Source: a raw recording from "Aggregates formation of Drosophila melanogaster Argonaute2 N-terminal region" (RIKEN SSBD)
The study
The authors purified the N-terminal region of Argonaute2 (residues 1-398, rich in glutamine and glycine) fused to mCherry and tested its aggregation in a cell-free assay, with and without added seeds. Per the methods, 5 µM monomer in 20 mM sodium phosphate, 50 mM NaCl, pH 7.4 was sealed with thioflavin T (ThT) in a Lipidure-coated glass chamber 145 µm deep.

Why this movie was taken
It is one of 10 stage positions revisited in a time-lapse made to follow ThT signal over time. The sample is inferred, not recorded, to be mCherry-Nter without added seeds. Single panel: grey is ThT fluorescence, which increases when the dye binds amyloid-like structure; mCherry was not imaged. Widefield, 100 ms exposure, one focal plane held by focus lock (probably at the glass surface), so anything at other depths would look blurred or be missed. 90 frames, 10 min apart, 0 to 890 min; the delay from mixing to the first frame is unknown, and no stimulus is recorded. Field 221 µm wide, 0.276 µm per pixel, downsampled. Contrast is fixed (gamma 0.7), with no background, bleaching or drift correction. Faint stationary dark spots and shading are probably dust and uneven illumination.

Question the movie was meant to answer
Does ThT fluorescence change over about 15 hours in this sample, and if so, when, where and in what form?

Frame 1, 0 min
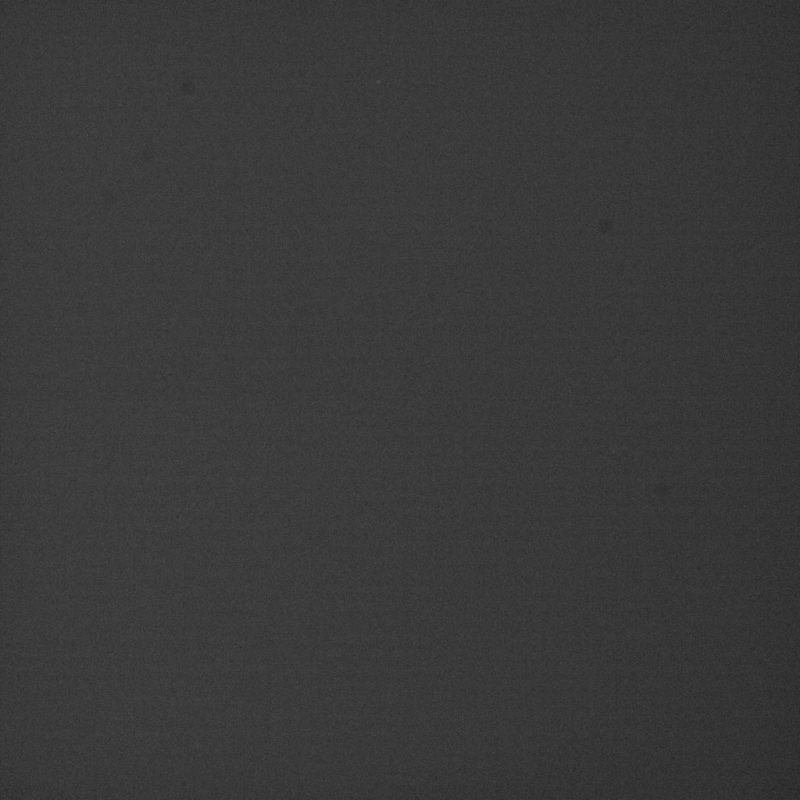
Argonaute2 is the slicer at the core of the fly's siRNA machinery, and its N-terminal region is a long glutamine- and glycine-rich stretch, probably largely disordered. In other proteins, such low-complexity regions can convert from soluble monomers into cross-β amyloid. That conversion is typically slow to nucleate and then faster, as fibril ends recruit monomers and template their fold; added seeds bypass the slow step. Here the region is isolated from the rest of Argonaute2 and fused to mCherry, at 5 µM in near-physiological pH and low salt, with no cells, chaperones or RNA. ThT reports the conversion because its fluorescence rises when cross-β grooves stop its two rings from rotating. If this sample is unseeded, as inferred, the test is whether the protein nucleates assemblies by itself within 15 hours.

At the first frame the protein shows no resolved amyloid-like assembly: ThT gives a low, nearly even signal across the field, without fibrils, clusters or networks, and the close-up is equally featureless. One or two barely visible specks could be tiny aggregates or noise. The even signal probably comes mostly from free dye and background. The protein is therefore probably still mainly soluble, although oligomers too small or too weakly ThT-binding, or assemblies outside this plane, would escape detection.

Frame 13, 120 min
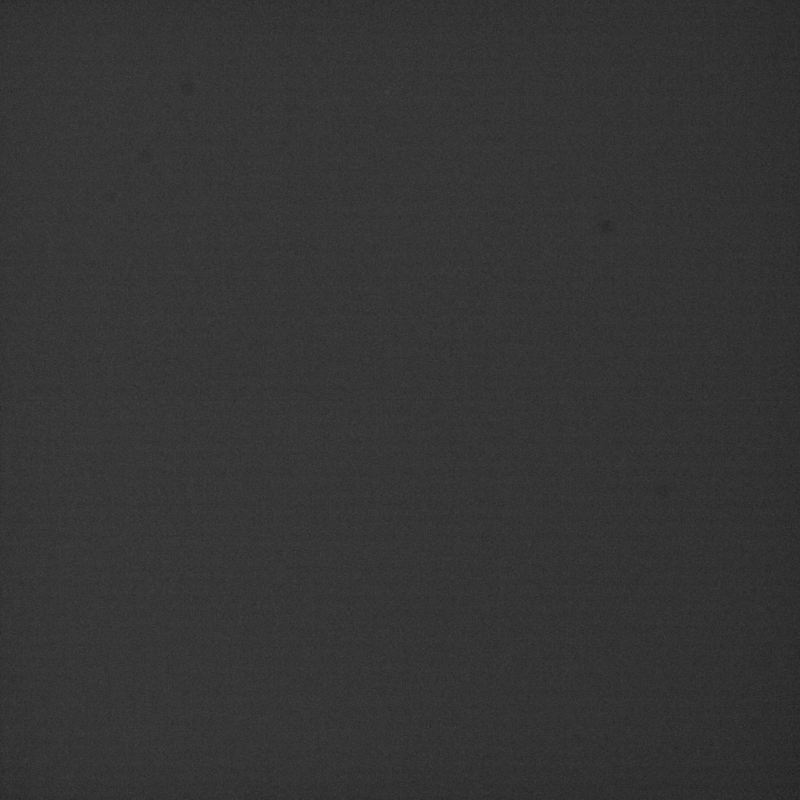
The Argonaute2 N-terminal region still forms no resolved amyloid-like assembly after two hours. No fibril, cluster or network that binds ThT appears in this plane, and the faint specks of the first frame have not grown into aggregates, so they give no sign of having acted as templates. The protein is probably still mostly soluble, as expected if nucleation is slow at 5 µM without seeds. A lag phase and a sample that never converts would look the same so far.

The even ThT signal falls slightly and gradually across the whole field. Growing cross-β structure should raise it, locally or overall, so the fall gives no support for conversion. It is more likely to come from bleaching, lamp drift or dye lost to the chamber walls than from assemblies dissolving, since none were resolved to begin with. Because this decline is uncorrected, it could hide a small rise from scattered, unresolved oligomers.

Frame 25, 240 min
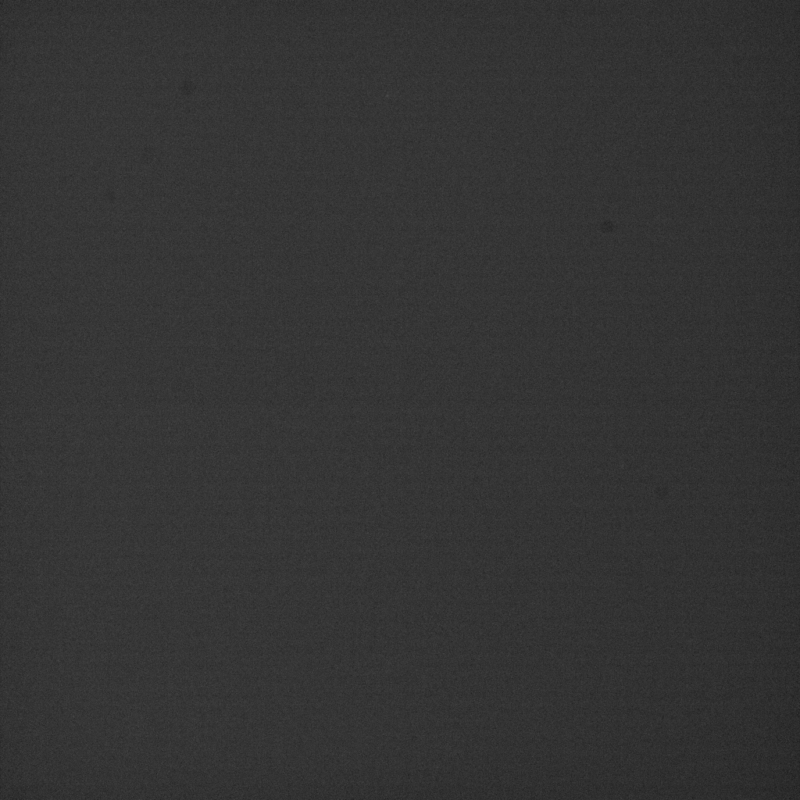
The Argonaute2 N-terminal region shows no visible conversion between two and four hours: no ThT-binding fibril, cluster or network appears in this plane, and none forms and then dissolves. If amyloid had nucleated here and begun to elongate, its ends should keep capturing monomer, leaving bright spots that persist and grow. One faint speck present since the first frame does persist, but it gains no brightness, so it is not templating detectably and may be debris. The quiet does not mean that nothing nucleates: in bulk amyloid assays many nuclei form during the lag and stay below detection (PMC4498454). A long lag and a sample that never converts still look the same.

The even ThT signal keeps slipping, by about 4%, roughly half its fall over the first two hours. This slowing decline suits lamp settling or dye adsorption approaching saturation somewhat better than steady bleaching, though this remains a guess. It gives no sign of widespread cross-β growth throughout the solution, but a few small oligomers could still go undetected.

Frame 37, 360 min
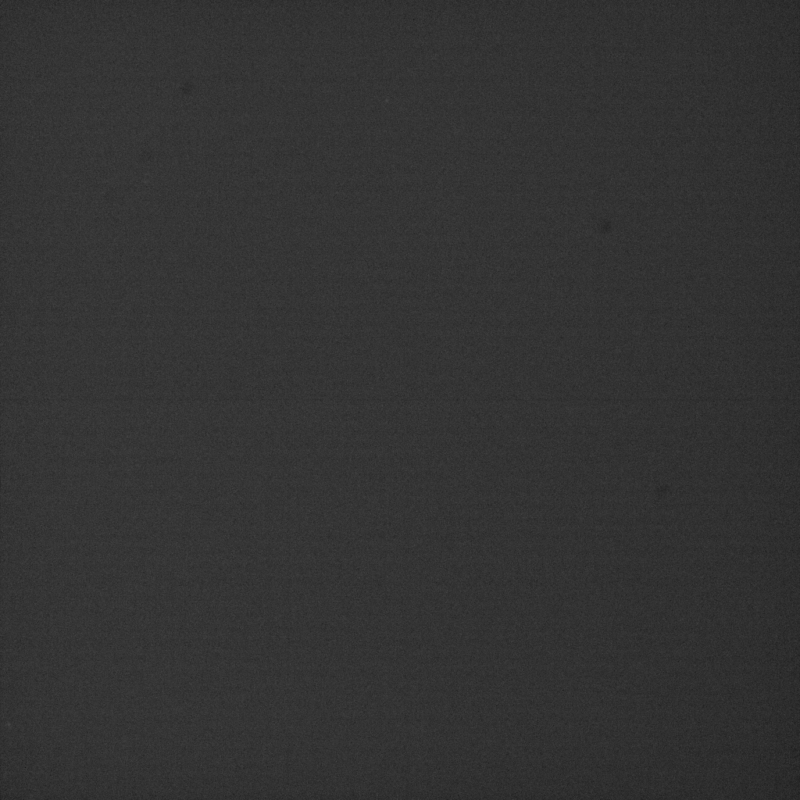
The Argonaute2 N-terminal region still shows no clear conversion to amyloid at six hours. The even ThT signal is now level within the flicker between frames, so the solution as a whole gives no sign of the accelerating rise expected once many fibril ends are recruiting monomer.

The few faint specks are not equivalent. The one in the upper part of the field has been there since the first frame and is no brighter after six hours, so it is either inert debris or an aggregate that captures no detectable monomer. A second, near one edge, is new: it is absent at 350 min and present at 360 min. It could be the first ThT-binding aggregate to reach this plane, formed elsewhere and carried in, but a single faint sighting cannot separate that from debris. Growth is what would tell them apart, because a templating aggregate that stays put should brighten as it captures monomer. For now most of the protein is probably still soluble or in forms that bind little ThT, and a long lag remains as plausible as no conversion.

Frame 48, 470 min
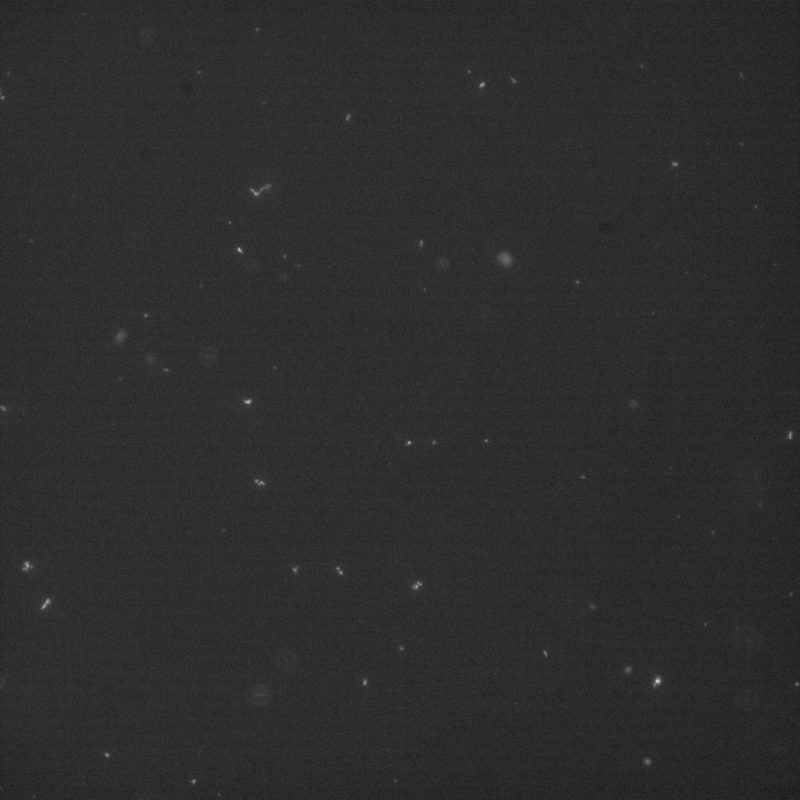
The Argonaute2 N-terminal region has begun converting, ending a lag of more than six hours in this plane. A few faint ThT-positive spots and blurred discs pass through from about 380 min, and sharp assemblies multiply to about 70 by 470 min, so "no conversion" is ruled out. If the sample is unseeded, the protein nucleated without added template.

The first assemblies are mostly travellers. About half of the sharp spots seen near 430 min are gone 20 min later, and blurred discs and rings change place between frames, so aggregates are suspended above the glass and assembly is not confined to it. From 450 min more of them stay. Among the fixed ones, a small cluster near the left edge, first seen at 410 min, holds its place and roughly triples in ThT signal by 470 min, as expected if it recruits monomer; it also gains an arm abruptly by 440 min, so some of that may be another aggregate joining.

The larger shapes arrive ready-made. A short rod below that cluster appears already bright between 460 and 470 min. A kinked fragment lies about 14 µm from a small fixed spot at 460 min; by 470 min the fragment is gone and a kinked chain about 6 µm long lies against that spot, so the fragment probably drifted in and stuck.

The even signal falls by about a tenth as assemblies accumulate, which could reflect protein and dye leaving solution, though uncorrected drift could contribute.

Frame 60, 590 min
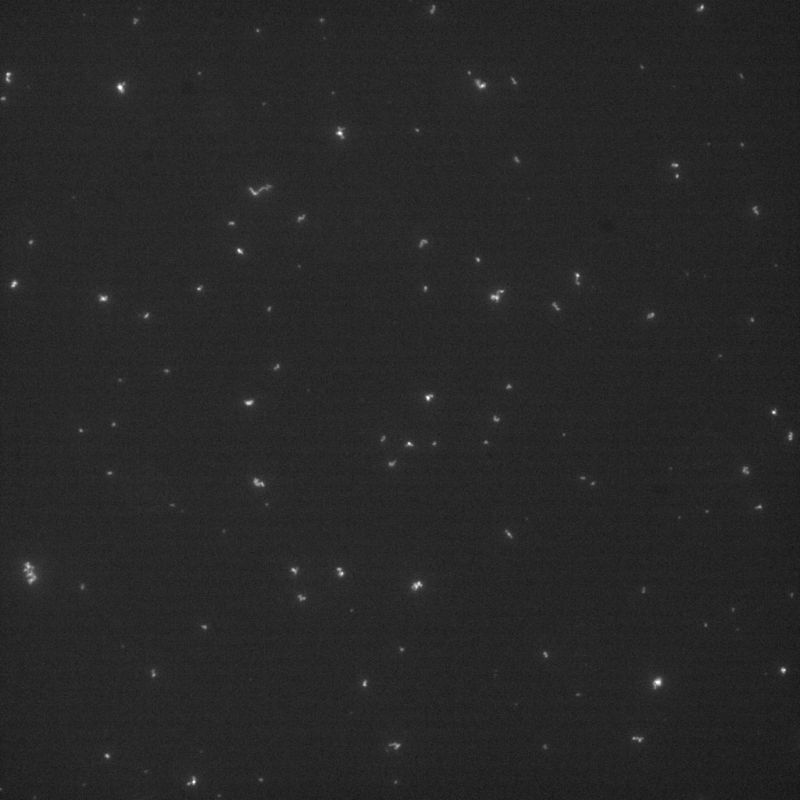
The Argonaute2 N-terminal region goes through its main burst: ThT-positive assemblies nearly double in number, mostly before about 550 min, while those already attached keep gaining ThT signal. Almost every fixed assembly brightens, by about 60% between about 480 and 590 min. Large and small ones gain in proportion, and late arrivals come in about as far along the curve as those long attached. Suspended and attached aggregates therefore probably draw on one shared monomer pool, although ThT can also bind or fluoresce better as fibrils mature, as in lysozyme (PMC10884809). The kinked chain brightens without lengthening, so it thickens or matures rather than visibly extending at its ends.

Clumping is the second route. The rod near the left edge is gone by 480 min and its neighbour has gained a lobe, with a combined signal close to the sum of the two. At least a dozen fixed spots then gain a lobe within one 10 min step; a blurred rod at 550 min, for example, is followed by a sharp rod lying on a faint spot about 8 µm away at 560 min. Attached spots offer only a few percent of the glass, so random landing would rarely do this: attached aggregates probably capture passing ones better than the coated surface does.

Drifting blurred aggregates become scarce by 570 min, so the suspended supply near the glass has thinned. The even signal falls by nearly a fifth as the assemblies brighten; a dimming lamp would lower both, so depletion of soluble protein or dye becomes more likely. ThT alone cannot show how much monomer is left.

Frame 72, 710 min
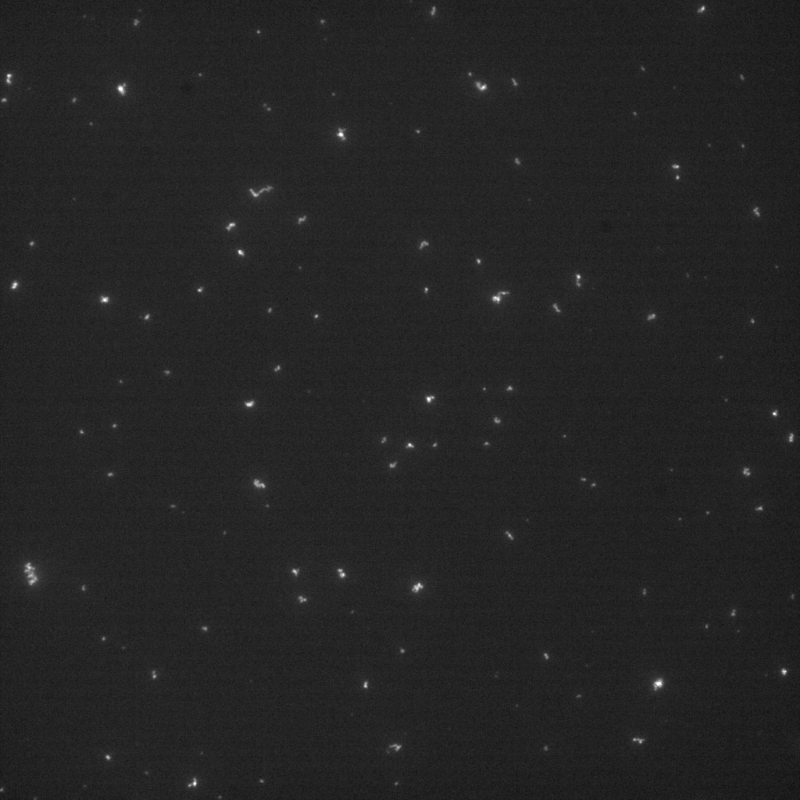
The conversion reaches a plateau in this plane. Assemblies attached by 590 min gain only about another 6% in ThT signal, nearly all of it by about 640 min, and then hold steady; the kinked chain keeps its length and shape. Their ends probably now find little free monomer, although blocked ends or saturated ThT sites would look similar.

What still changes is mainly delivery from solution, now a trickle of about ten mostly small assemblies. Two blurred discs at 610 min are replaced by sharp, fixed spots at or near the same places by 620 to 630 min, so suspended aggregates probably settled and stuck.

Some of the late arrivals still join what is already there. One small cluster just below the kinked chain enlarges in a single step between 590 and 600 min and gains a lobe between 660 and 670 min; a separate aggregate is seen about 9 µm away only at 660 min, and was probably the one captured. Steps with stillness between them suit joining better than steady monomer addition.

The even signal declines by a little over a tenth, more slowly than during the burst, consistent with depletion nearing its end or with drift. No assembly visibly dissolves, so the attached material appears stable.

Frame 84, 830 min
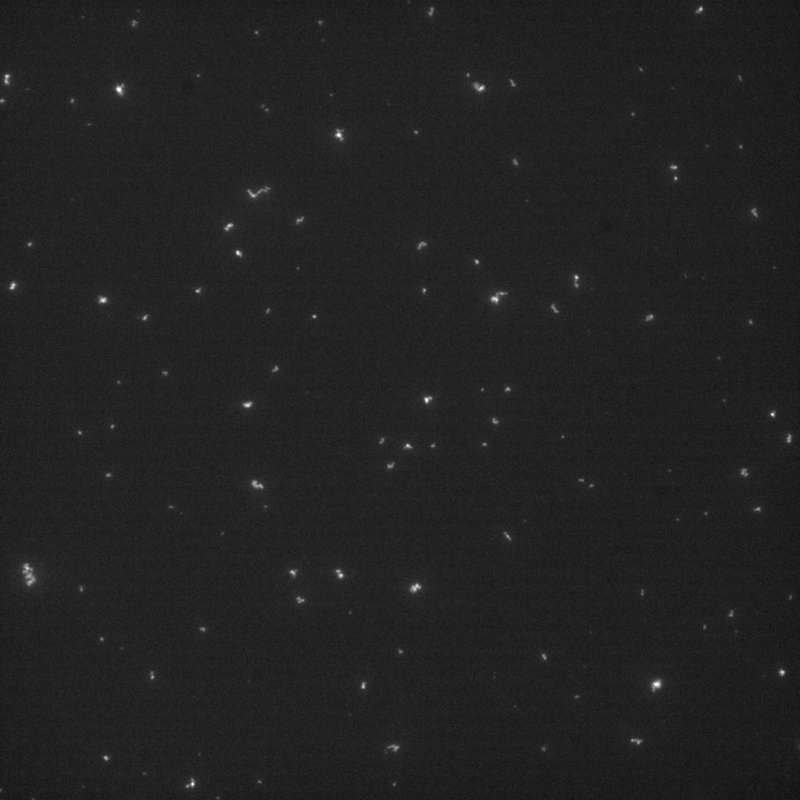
The Argonaute2 N-terminal region now sits at a plateau in this plane. Essentially every ThT-positive assembly present at 710 min is still there at 830 min, with no convincing new arrival. The trickle from solution has therefore all but stopped, at least near this surface.

The assemblies also keep their spacing and orientation, and all share one displacement of less than 1 µm that is probably stage drift, so they appear firmly stuck to the glass. Neither the kinked chain nor the large lobed cluster near the left edge clearly extends, breaks up or dissolves, as expected of stable cross-β material. No new small spots gather around the established clusters, so there is no sign here of their surfaces nucleating further aggregates.

The simplest reading is that little convertible monomer remains, but inactive fibril ends could also stall growth. The even ThT signal still slips by roughly 6%, and the attached assemblies now dim by about 4% alongside it. Because both fall together, unlike during the burst, much of this late loss is probably a weaker lamp or bleaching rather than further depletion or dissolution.

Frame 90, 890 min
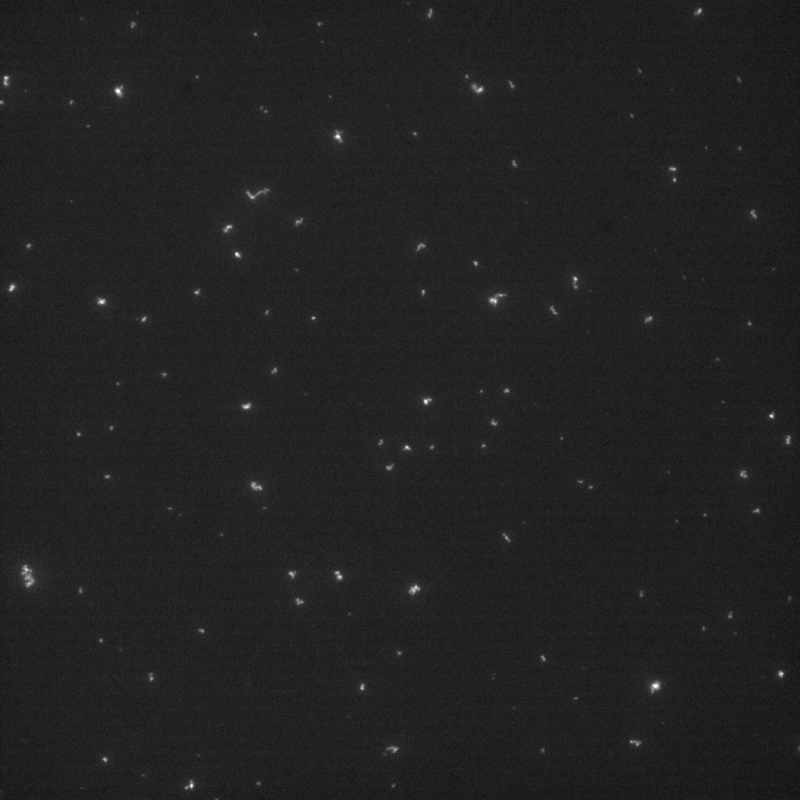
The Argonaute2 N-terminal region stays at its plateau through the last hour. Every ThT-positive assembly I can follow persists with the same shape, including the kinked chain and the large lobed cluster near the left edge. None clearly grows, joins a neighbour or dissolves, and no convincing arrival comes from solution. The even ThT signal is also almost level, so conversion near this surface has probably ended, through monomer depletion or inactive fibril ends.

Over the whole recording, ThT rises locally rather than throughout the solution: a long quiet phase, a burst of arrivals from about 400 to 550 min, continued brightening of attached assemblies until about 640 min, then a plateau of scattered, surface-bound clusters. That time course fits nucleated amyloid-like assembly, spontaneous if the sample is unseeded. Because many assemblies landed already formed, however, the six-hour lag includes settling time, and the first nuclei probably arose earlier, elsewhere in the chamber. ThT alone cannot prove amyloid structure.

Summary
The N-terminal region of Argonaute2 probably stays largely soluble until nuclei form whose ends can template incoming monomers into ThT-binding, amyloid-like structure. From 0 to about 360 min no convincing assembly appears in this plane. Faint aggregates pass through from about 380 min, sharp ones reach about 70 by 470 min and nearly double again by 590 min, mostly before 550 min.

Three processes build this population. Many assemblies arrive already formed: blurred aggregates drift, and sharp, fixed ones later appear at or near such sites. Almost all attached assemblies then brighten in place, by about 60% between about 480 and 590 min and a little more until about 640 min, as expected of monomer capture. Finally, aggregates land on those already attached, as when the rod near the left edge is gone by 480 min and its neighbour gains a lobe; at least a dozen others gain a lobe in one step.

After about 590 min additions dwindle, and from 710 to 890 min the attached assemblies persist with nearly unchanged shapes. Little convertible monomer probably remains, although inactive fibril ends or saturated ThT sites could look similar.

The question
Partly answered. ThT fluorescence clearly changes, and its timing and form in this plane are clear. The 0 and 240 min frames show only an even, low signal; 470 min shows scattered dots, short rods, a kinked chain and blurred suspended aggregates; 710 and 890 min show a stable population of compact, separate clusters. The signal rises locally while the even background falls.

The movie does not establish when or where nucleation began, because settling delays detection and the mixing delay is unknown; in bulk amyloid assays nuclei form throughout the lag (PMC4498454). It cannot show spontaneity without confirmed seed status and controls, or total conversion, since ThT cannot quantify soluble protein and drift is uncorrected.

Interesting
Attached assemblies of different size and arrival time brighten along one common curve, and late arrivals join it part-way. Suspended and attached aggregates therefore probably share one monomer pool, so the glass collects more than it catalyses. The kinked chain brightens without lengthening, which suggests thickening or maturing ThT sites rather than visible end growth. Confidence is fairly high in the curve, moderate in the cause, because ThT can brighten on individual aggregates as they mature (PMC10884809). Late addition of differently labelled monomer, with mCherry imaging and electron microscopy, would separate added protein from brighter dye, and would show whether plateau ends are still active.

Aggregates land on attached ones far more often than the few percent of glass those occupy would predict. Attached aggregates are probably stickier than the coated surface, so clumping shapes the compact, lobed clusters. Confidence is moderate, since flow or sliding along the glass could also bring aggregates together. Imaging z-stacks every few seconds, other coatings and an inverted chamber would test capture, settling and surface growth.

The even signal falls before assemblies appear, and fastest as they accumulate. During the burst it falls while attached assemblies brighten, which a dimming lamp cannot explain, so depletion of soluble protein or dye is plausible with moderate confidence. After 710 min both fall together, pointing to lamp or bleaching. ThT-only and protein-only chambers, and assays of pelleted versus soluble protein, would distinguish these.

